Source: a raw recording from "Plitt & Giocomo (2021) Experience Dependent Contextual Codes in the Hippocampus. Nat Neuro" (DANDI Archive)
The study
Head-fixed mice run along virtual-reality tracks whose appearance is blended between two extremes (morph 0 and 1) while hippocampal CA1 is imaged by two-photon microscopy through an implanted cannula. The authors ask how prior experience shapes the way CA1 represents position and context.

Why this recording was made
It is one of many sessions, not chosen for what it shows, so it may be uneventful. Awake male mouse F2 (CaMKII-cre) is in the frequent morph group, shown all morphs equally often. Excitatory neurons in the pyramidal layer express GCaMP6f, brighter as calcium rises. Left: fluorescence. Right: the same field, rise above each pixel's median in this clip divided by local noise; fine speckle is noise, and steady brightness is removed. 140 frames, 0-44.95 s, about 0.32 s apart; each averages 5 raw frames, with 2x2 binning, rigid alignment and smoothing over neighbouring frames, so fast events are blurred. Scale not recorded; orientation may be rotated or mirrored. Lap 47 (morph 0.25) 2.8-26.0 s; lap 48 (morph 1) from 28.8 s past the end. Rewards 16.3 and 43.1 s; licking 14.8-18.0, 37.1-40.9, 42.0-44.9 s. Mean speed is near zero at 16-18 s and from 42 s.

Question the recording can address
Which cells are active, when, and does activity relate to position, running, reward or track appearance?

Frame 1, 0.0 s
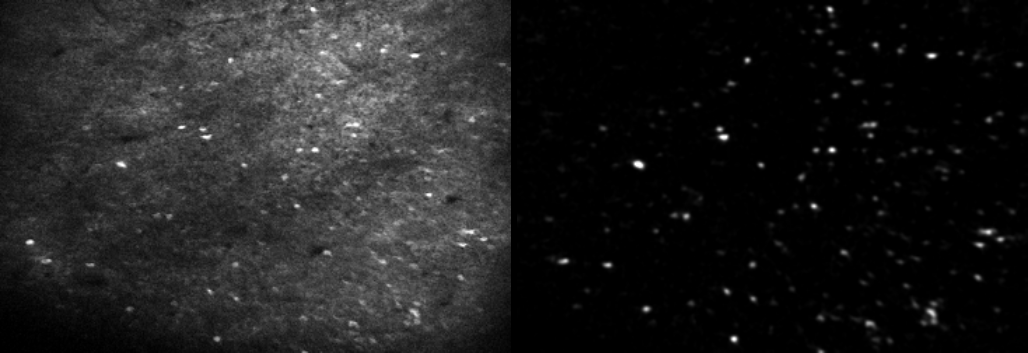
CA1 pyramidal neurons are packed in a thin sheet, and this plane cuts through a large patch of it, with blood vessels crossing as dark, unlabelled gaps. Each excitatory cell carries GCaMP6f, so a burst of spikes lets calcium into the soma and brightens it for roughly a second or longer. From other work, CA3 and entorhinal inputs drive these cells while local interneurons keep firing sparse, so that many become place cells, each firing over a limited stretch of track. Cells may also change their fields, or fall silent, when the surroundings change. Here the mouse is about to run a morph 0.25 lap and then a morph 1 lap, which lets us ask whether the active set follows position, reward, running or track appearance, though one lap of each cannot settle that.

Now, before lap 47 begins, the network is already sparsely active: several dozen scattered somata stand above their own medians, a few of them strongly, while most of the sheet stays at baseline. Active neighbours, such as the close pair left of centre in the close-up, sit among silent cells, as expected if firing is selected cell by cell. This set probably belongs to the end of the previous lap or the interval between laps; some calcium may be left over from earlier spikes.

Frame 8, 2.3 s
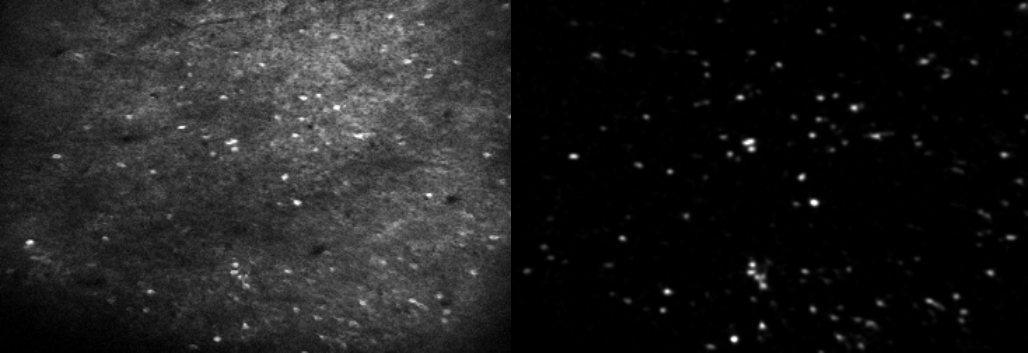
The active ensemble is handing over from one set of pyramidal cells to another before lap 47 begins. The strongly active cell and the close pair from the opening frame fade over about two seconds, as calcium is cleared and GCaMP6f unbinds it, while other somata rise at staggered times and the network stays sparse. The staggering looks more like sequential recruitment than one synchronous burst. Because the mouse is running here, at roughly 20-30 cm/s, the sequence may follow its progress through the end of the track or the gap between laps, but position within this interval is not given.

In the lower middle of the field, one cell peaks at about 1 s, then several close neighbours join it by 1.9-2.3 s. Shared input could recruit them together, though in other CA1 imaging neighbouring place cells were no more alike in tuning than distant ones (PMC12933062), so chance is plausible. Near the centre, one cell fades by 1.3 s and the soma directly beside it becomes bright by 1.9 s. The second signal is centred on a different spot, about half a cell away, so this is probably a handover between touching neighbours rather than one cell firing twice.

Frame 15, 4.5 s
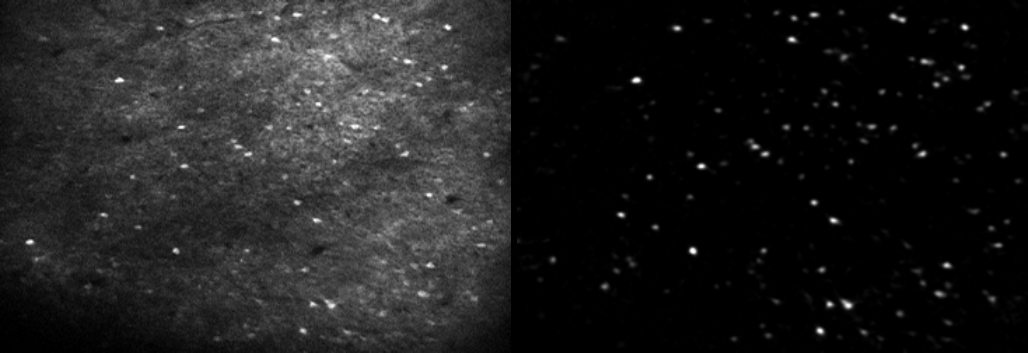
As lap 47 begins at 2.8 s, CA1 keeps handing activity from one sparse set of pyramidal cells to the next, with no field-wide burst marking the start. The lower-middle cluster fades to near baseline by 3.9 s, as expected once spiking stops and calcium is cleared. Its cells dim over a similar period, which fits shared input but could simply reflect similar indicator decay.

Meanwhile new cells join at different times: one soma to the left of that cluster goes from silent at 3.2 s to strongly active by 3.9 s, while another, near the upper left of the field, becomes bright only at 4.2-4.5 s. One cell near the centre stays active across the lap boundary and dims only after about 3.9 s, so the start does not reset every cell.

The newcomers are probably early-track place cells, but position, running and the new morph 0.25 scene are still confounded. The cell bright throughout at the left edge barely departs from its own median, so its brightness is not evidence of a new event.

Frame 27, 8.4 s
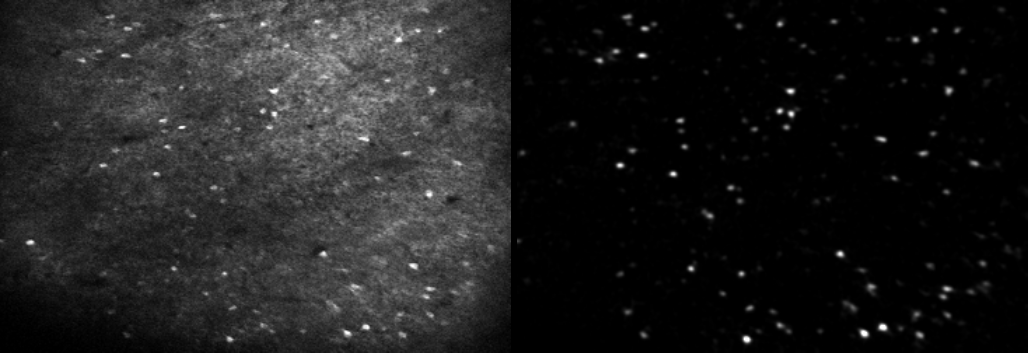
CA1 has now replaced nearly all of its strongest early-lap cells, as expected if place cells hand over to one another along the track. The upper-left cell recruited at about 4.2 s stays bright to 5.5 s and has halved by 6.5 s; a different nearby cell then takes over, peaking at 7.1-7.8 s. Near the centre, a cell that was active at 0 s fires a second bout, peaking at 5.5-5.8 s, which shows that one neuron need not be limited to a single bout. Several cells above it peak at about 6.5 s and fade by 7.8 s, before a separate tight trio brightens by 8.4 s. This order does not sweep across the tissue: a cell's place in the sheet does not predict its firing time.

Active periods differ: many cells last one to two seconds, but one at the lower edge stays bright from about 5 s to 8.4 s. It probably keeps spiking, perhaps across a wider field, since decay from a single burst would be dimming steadily.

No licking or reward occurs here, so neither can be driving this turnover. Position, elapsed time and running remain entangled.

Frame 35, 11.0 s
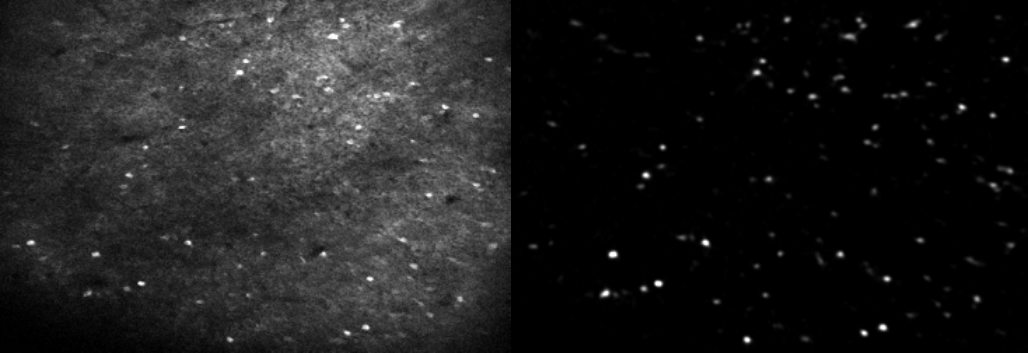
CA1 keeps passing activity to new pyramidal cells partway through lap 47, while a few cells hold on through the turnover. In the left half of the field, two strong cells of 8.4 s are dim by 9.4 s. One lower-left cell goes from faint at 8.7 s to very bright at 9.4 s, a second is strong by 10.0 s and two more by 10.7 s. These staggered onsets again suit place cells with offset fields, although elapsed time would give the same order on a single lap.

The tight trio near the centre comes apart: two cells fade by 9.4 s, but the third stays clearly active longer. Any input they share therefore does not fix how long each fires.

The lower-edge cell active since about 5 s is still bright, as are a neighbour just to its right and a third lower-edge cell farther left, both recruited at about 8 s. Six seconds strengthens the case for continued spiking, perhaps from a broad field or running-related drive. Reward and licking are still absent.

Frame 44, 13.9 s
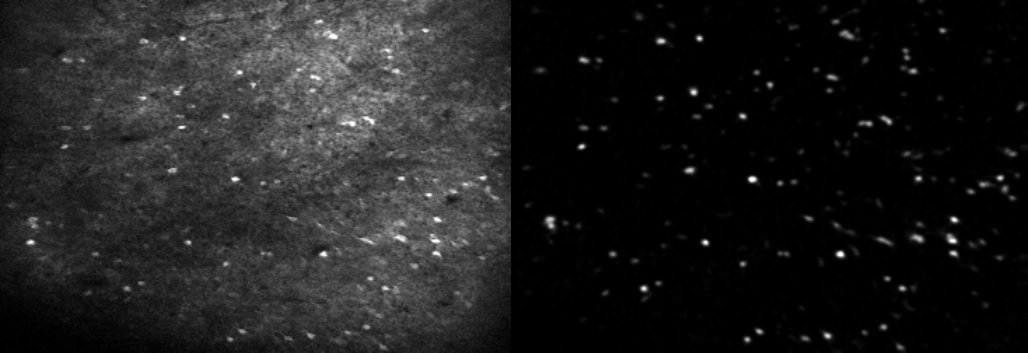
CA1 recruits another set of pyramidal cells in the last seconds before licking starts at 14.8 s, and the active set grows by about half, from under 40 clearly active cells at 11.0 s to more than 55 by 13.6 s. The mouse is slowing slightly, to about 18 cm/s, so faster running cannot explain the growth. In other work CA1 place fields accumulate near a learned reward site (PMC9636178), which would give such a swell, but one pass cannot show that it belongs to this stretch of track.

Three of the four strong lower-left cells of 11.0 s fade over about two seconds. A cell just left of centre, quiet at 11.0 s, is bright by 11.6 s and stays so. Toward the right, three neighbouring cells are quiet at 12.3 s, active together at 12.9 s and brighter by 13.6 s. Their near-joint onset suggests shared drive or overlapping place fields, though coincidence is possible. These recruits precede licking and reward, so neither can have triggered them.

The long-active lower-edge cell dims from about 12 s and is faint by 13 s, after roughly seven seconds, so its firing is bounded, which fits a broad field. Near the new trio, some active profiles are elongated, probably dendrites or obliquely cut somata, so not every spot need be a separate cell.

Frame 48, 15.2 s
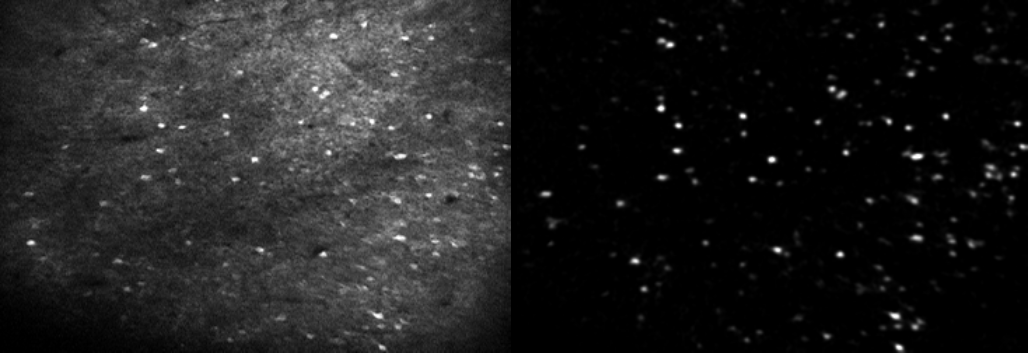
CA1 turns over again as the mouse goes from approach to licking at 14.8 s, with the active set at its largest so far, about 60 cells, but no field-wide burst marks the first licks. The three neighbouring cells recruited before 13.9 s dim within about half a second of one another, from roughly 14.0 to 14.6 s, so they share a decline as well as an onset. That strengthens the case for overlapping fields or common input, though similar indicator decay contributes. The cell just left of centre also fades.

Their replacements are staggered. Above the fading trio, one cell climbs from 14.2 s and is very bright by 14.6 s; an upper-left cell and another near the centre follow similar courses. A close pair in the upper middle becomes strong only at 15.2 s, so licking could contribute there. The earliest recruits precede licking, arguing against licks as their trigger.

Position on the approach to reward probably explains much of this turnover, but anticipation or slowing could too. Reward itself is still a second away.

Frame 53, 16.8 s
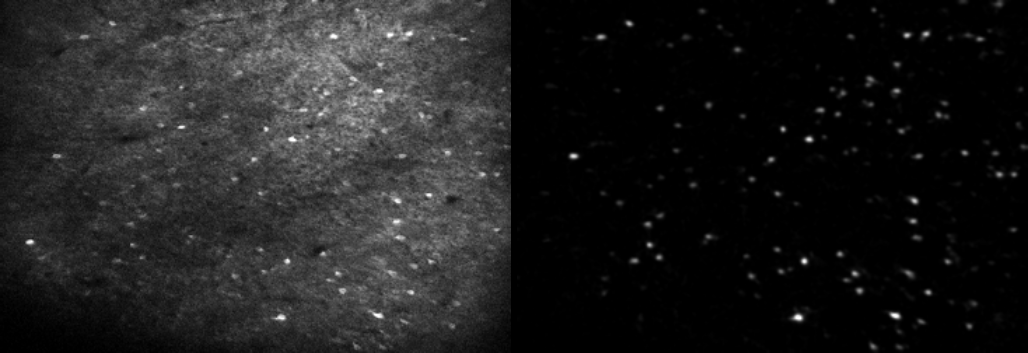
CA1 activity peaks and then shrinks as the mouse stops: more than 60 cells are active at 16.2 s, the most so far, and about a third fewer clearly active cells remain half a second later. Reward delivery at 16.3 s brings no field-wide burst. The upper-middle pair that I linked tentatively to licking is fading by 16.2 s while licking continues, so ongoing licking alone does not sustain it.

A lower-edge soma climbs from faint at 15.2 s to bright by 15.8 s and stays so, while one near the centre and another in the lower middle emerge around 15.8 s and strengthen over the next half second. All three start before reward, so stopping, expectation or the reward location are better candidates than its delivery. A far-left cell rises at 16.2 s and peaks at 16.5 s, too close to reward, given the smoothing, to say which came first.

By 16.8 s most active cells are dimming with few strong newcomers, probably because the mouse, held at about 325 cm, no longer moves through successive fields. A lower-right cell nevertheless stays bright throughout, so activity does not simply track movement.

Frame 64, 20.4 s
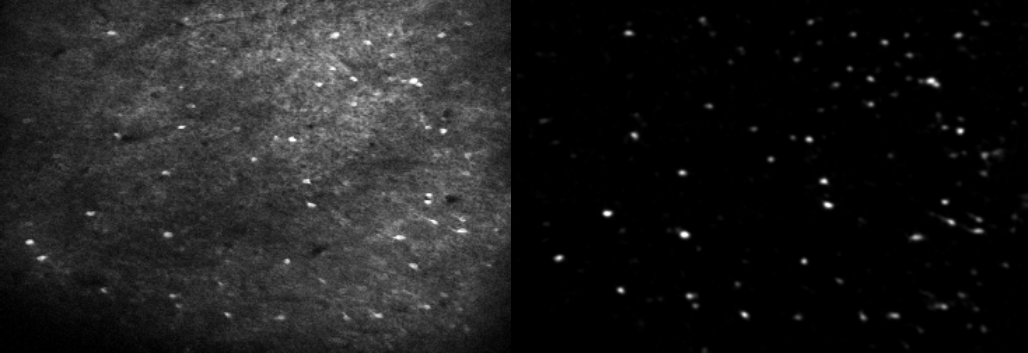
CA1 quiets while the mouse stands and licks, then fills with new active pyramidal cells once the reported stop ends at 18.0 s. From 16.8 to 18.1 s most active somata dim, including the bright lower-edge and lower-right cells, and only a few strong ones remain. By 18.8-19.1 s many others have joined, and by 20.4 s a different sparse set dominates. This strengthens the idea that turnover depends on moving through successive place fields, although licking ends at the same time.

Stopping does not silence everything: one upper-right cell brightens by 17.5 s and a lower-left pair by 18.1 s. They could reflect reward consumption, the stopping place or preparation to run. One of that pair soon fades, but its partner stays bright beyond 20 s, so it is not tied to the stop alone.

After the stop, recruitment is staggered. Right-hand cells strengthen by 19.1 s, while a close pair near the centre lights up one after the other, at 19.7 and 20.4 s, as offset fields would predict.

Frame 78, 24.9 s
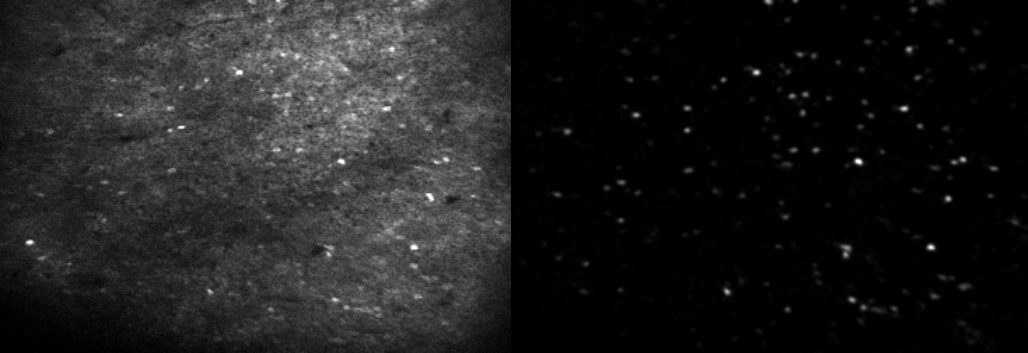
CA1's active set shrinks as lap 47 nears its end, even though the mouse is speeding up. From 35-40 cells at 21-22 s it falls to little more than 20 by 24-25 s, as low as during the stop, while running rises from about 9 to 32 cm/s. Running alone therefore does not keep many cells active; fewer fields beyond the reward site could explain the drop. The few active cells still hand over, with licking and reward both past.

The close central pair stays bright to 21.0 s, then declines; the upper cell is nearly gone by 22.6 s and the lower persists slightly longer, so their fields probably overlap. A separate group in the upper middle peaks around 23.3 s and most of it fades over the next second or so, though one member stays active. Meanwhile a right-hand cell peaks at 24.3 s, and one near the centre climbs to very bright by 24.6-24.9 s.

One lower-left soma dims after 20.4 s, then rebounds strongly at 22.6-23.3 s. Calcium clearance cannot produce that rise, so it probably fired a second bout, perhaps from a second field or a split one.

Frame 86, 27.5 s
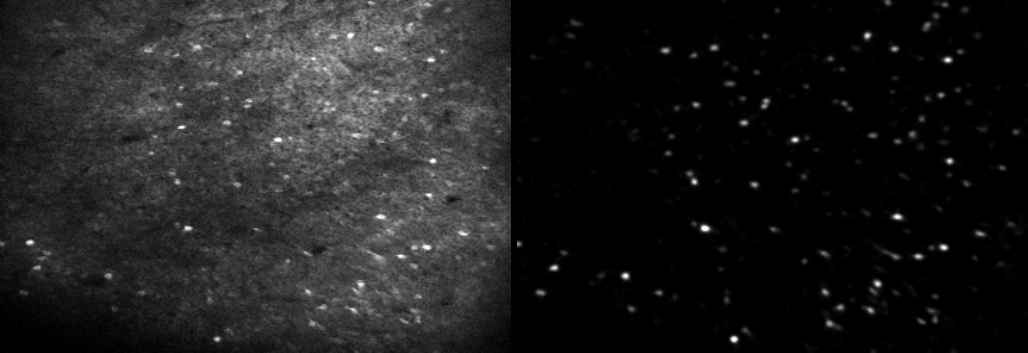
CA1 refills as lap 47 ends at 26.0 s: from little more than 20 active cells at 25 s, the set nearly doubles to over 40 by 27.2 s, before lap 48 begins and without any licking or reward. The central cell that was very bright at 24.9 s fades over about a second. A lower-edge cell emerges around 25.9 s and is strong from 26.2 s through 27.5 s, so firing does not pause at the boundary. It sits exactly where a soma was strongly active just before lap 47, and roughly ten other cells from that earlier gap also return. At 26.5 s the active pattern resembles that of 0 s more than any other earlier moment outside the last few seconds, so part of the network probably encodes the end of the track or the passage between laps.

Recruitment also becomes locally dense: several lower-right neighbours are weak or silent at 26.5 s but active together by 27.2 s, while two cells just above them brighten. A shared response to the transition could explain this, but so could overlapping fields or a slight shift in imaging depth. A slender profile that strengthens from 26.5 s is probably a dendrite, so these signals need not all be separate cells.

In the lower left, another cell becomes bright only at 27.5 s, so onsets remain staggered. Because lap 48 has not started, these newcomers are not evidence of a morph 1 response.

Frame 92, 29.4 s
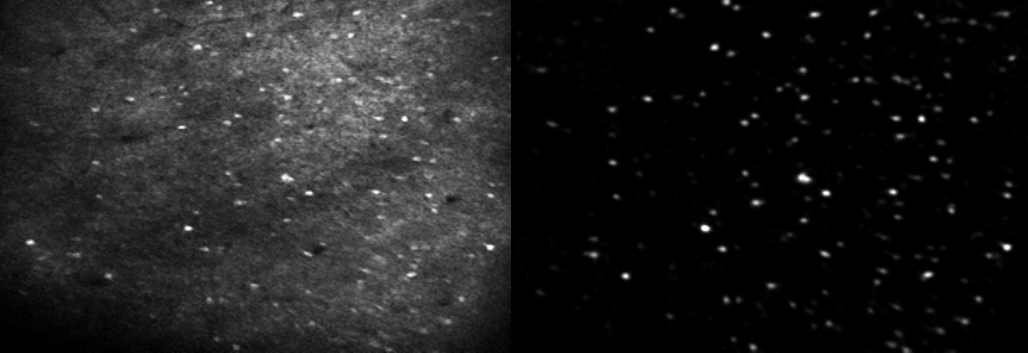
CA1 crosses into lap 48 at 28.8 s as it did into lap 47, by staggered replacement rather than a network-wide reset, even though the track changes from morph 0.25 to morph 1. Most of the lower-right group fades gradually from 27.5 s, along with the slender, probably dendritic profile. Just above it, one soma goes from faint at 27.8 s to very bright by 28.5 s, and neighbours follow from 28.1 to 28.5 s. These different time courses make a shift in imaging depth a less complete explanation for the earlier dense recruitment.

Those newcomers precede the reported start, so their onset is not evidence of a response to lap 48. A bright spot near the centre, perhaps two touching cells, is the better candidate: faint at 28.8 s, it becomes very bright by 29.4 s. Early-track position, running or the new scene could each drive it. Two lower-left cells stay active across the boundary, so some firing persists despite the lap change.

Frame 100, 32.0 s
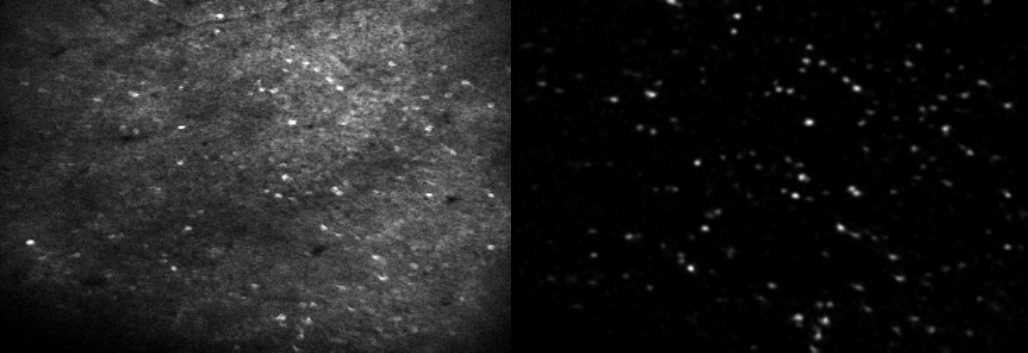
CA1 moves through the first three seconds of lap 48 by the same staggered handover as in lap 47, with no sign that the morph 1 scene recruits one large, fixed ensemble. The bright central spot holds until about 30.7 s and then dims. Meanwhile its neighbours take turns: one just above is clear by 30.4 s, two below and to the left peak at about 30.7 and 31.0-31.7 s, and a close pair to the right joins one cell after the other, at about 31.0 and 32.0 s. Offset place fields would produce this order, but elapsed time fits equally well.

To the upper right, several cells brighten at 30.4-31.0 s and weaken by 31.7 s, while a lower-edge cluster emerges from 31.0 s. The two lower-left cells that spanned the lap boundary decline at different rates, so their firing probably ended at different times. Below the centre, a spot with a thin trailing process strengthens at 31.7-32.0 s, probably a soma with a dendrite.

Over these first 80 cm about 100 cells are strongly active, but only seven of them were also active over the same stretch of lap 47, no more than expected from mismatched stretches. The early-lap ensemble is therefore mostly new. A change with track appearance would do this, but so would ordinary lap-to-lap variation.

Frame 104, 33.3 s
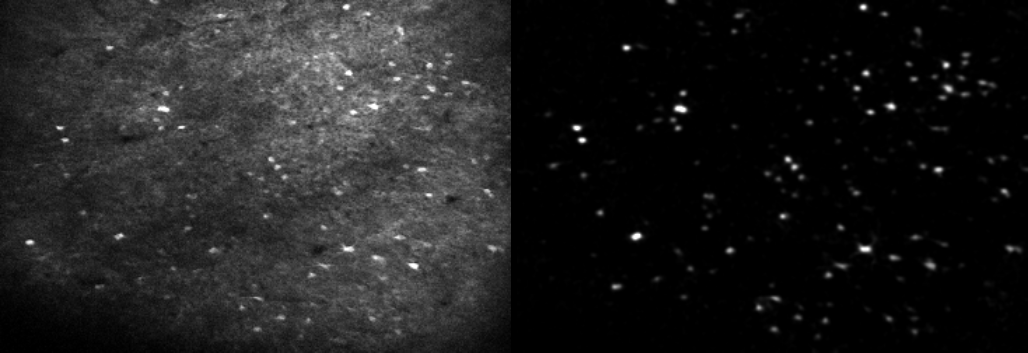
CA1 replaces much of its early-lap 48 ensemble within about a second, again through separate onsets rather than a field-wide burst. The strong cell above the centre fades from 32.3 s and is faint by 33.3 s, and the lower-edge cluster weakens by 32.7 s, while two adjoining central cells climb at 32.3-32.7 s and stay active.

In the upper left, several close neighbours become active by 32.7 s; one profile, perhaps two touching cells, is very bright by 33.0 s while the others stay weaker. Shared input or overlapping fields could recruit them together, but their unequal responses argue against uniform local drive. Farther left, one cell of a pair leads and its partner catches up by 33.3 s, as offset fields would predict.

Below the centre, the soma and its trailing process both dim, the process sooner: at 33.0 s the process has lost about two thirds of its peak and the soma less than a fifth. This fits one neuron whose thin dendrite clears calcium faster, though out-of-focus or overlapping signal could still distort so dim a process. Licking and reward are absent, so neither drives this turnover; position, time and the morph 1 scene remain inseparable.

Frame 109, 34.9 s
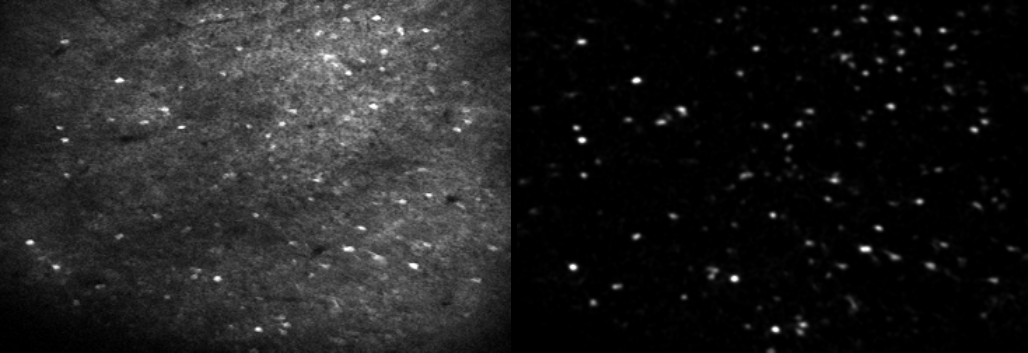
CA1 keeps handing over across lap 48 as the mouse runs, and new cells join one after another throughout the field. At the lower edge one soma is strong by 33.6 s. In the lower left another climbs from 34.0 s, and a lower-middle cell becomes bright only at 34.6-34.9 s. Meanwhile the two central cells and the upper-left profile from the last note fade, as they would if the mouse were leaving their fields.

Durations differ too. A far-left cell peaks near 34.0 s and is dim by 34.9 s, whereas a strong cell right of centre stays bright throughout and so probably keeps spiking. Just above the brief one, the pair that was equally active at 33.3 s separates, one cell dimming while the other stays bright, so they do not share one firing period.

In the lower right, a soma and thin process brighten together by 33.6 s, and the process fades first. This repeats the earlier pattern and supports a soma with its dendrite. Licking begins only at 37.1 s, so it is not a trigger.

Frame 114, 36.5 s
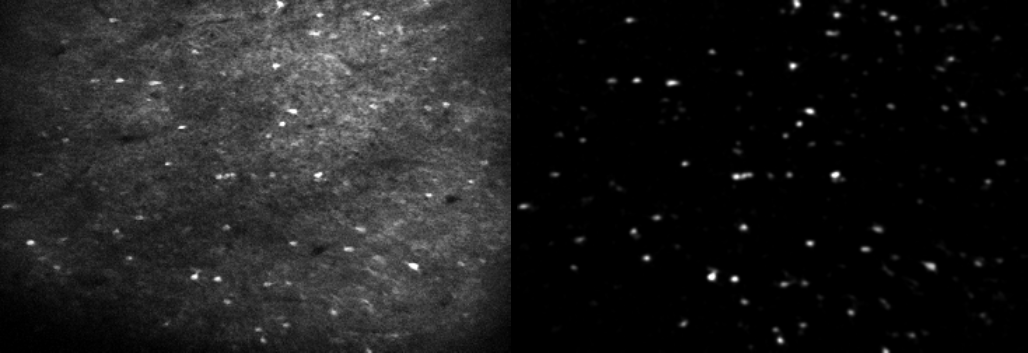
CA1 makes another staggered handover in the last two seconds before licking begins at 37.1 s, with the clearest local sequence just left of centre. There, an elongated profile, probably two touching cells, climbs from weak at 34.9 s to very bright by 35.6 s. A cell at its left end joins at 35.9 s and is the brightest of the row by 36.5 s, as the first profile fades. Offset place fields would give this order; elsewhere cells hold their places, so image drift is unlikely.

To the right, one of two adjoining cells takes over from the other by 35.6 s and stays bright. Above them, a diagonal pair strengthens together by 35.2-35.6 s and also persists, which suggests overlapping fields or shared input. Two further cells in the upper middle become strong only at 36.2-36.5 s, while the strong far-left and lower-edge cells of 34.9 s fade.

Licks cannot have triggered these recruits, but anticipation, position and elapsed time all remain possible.

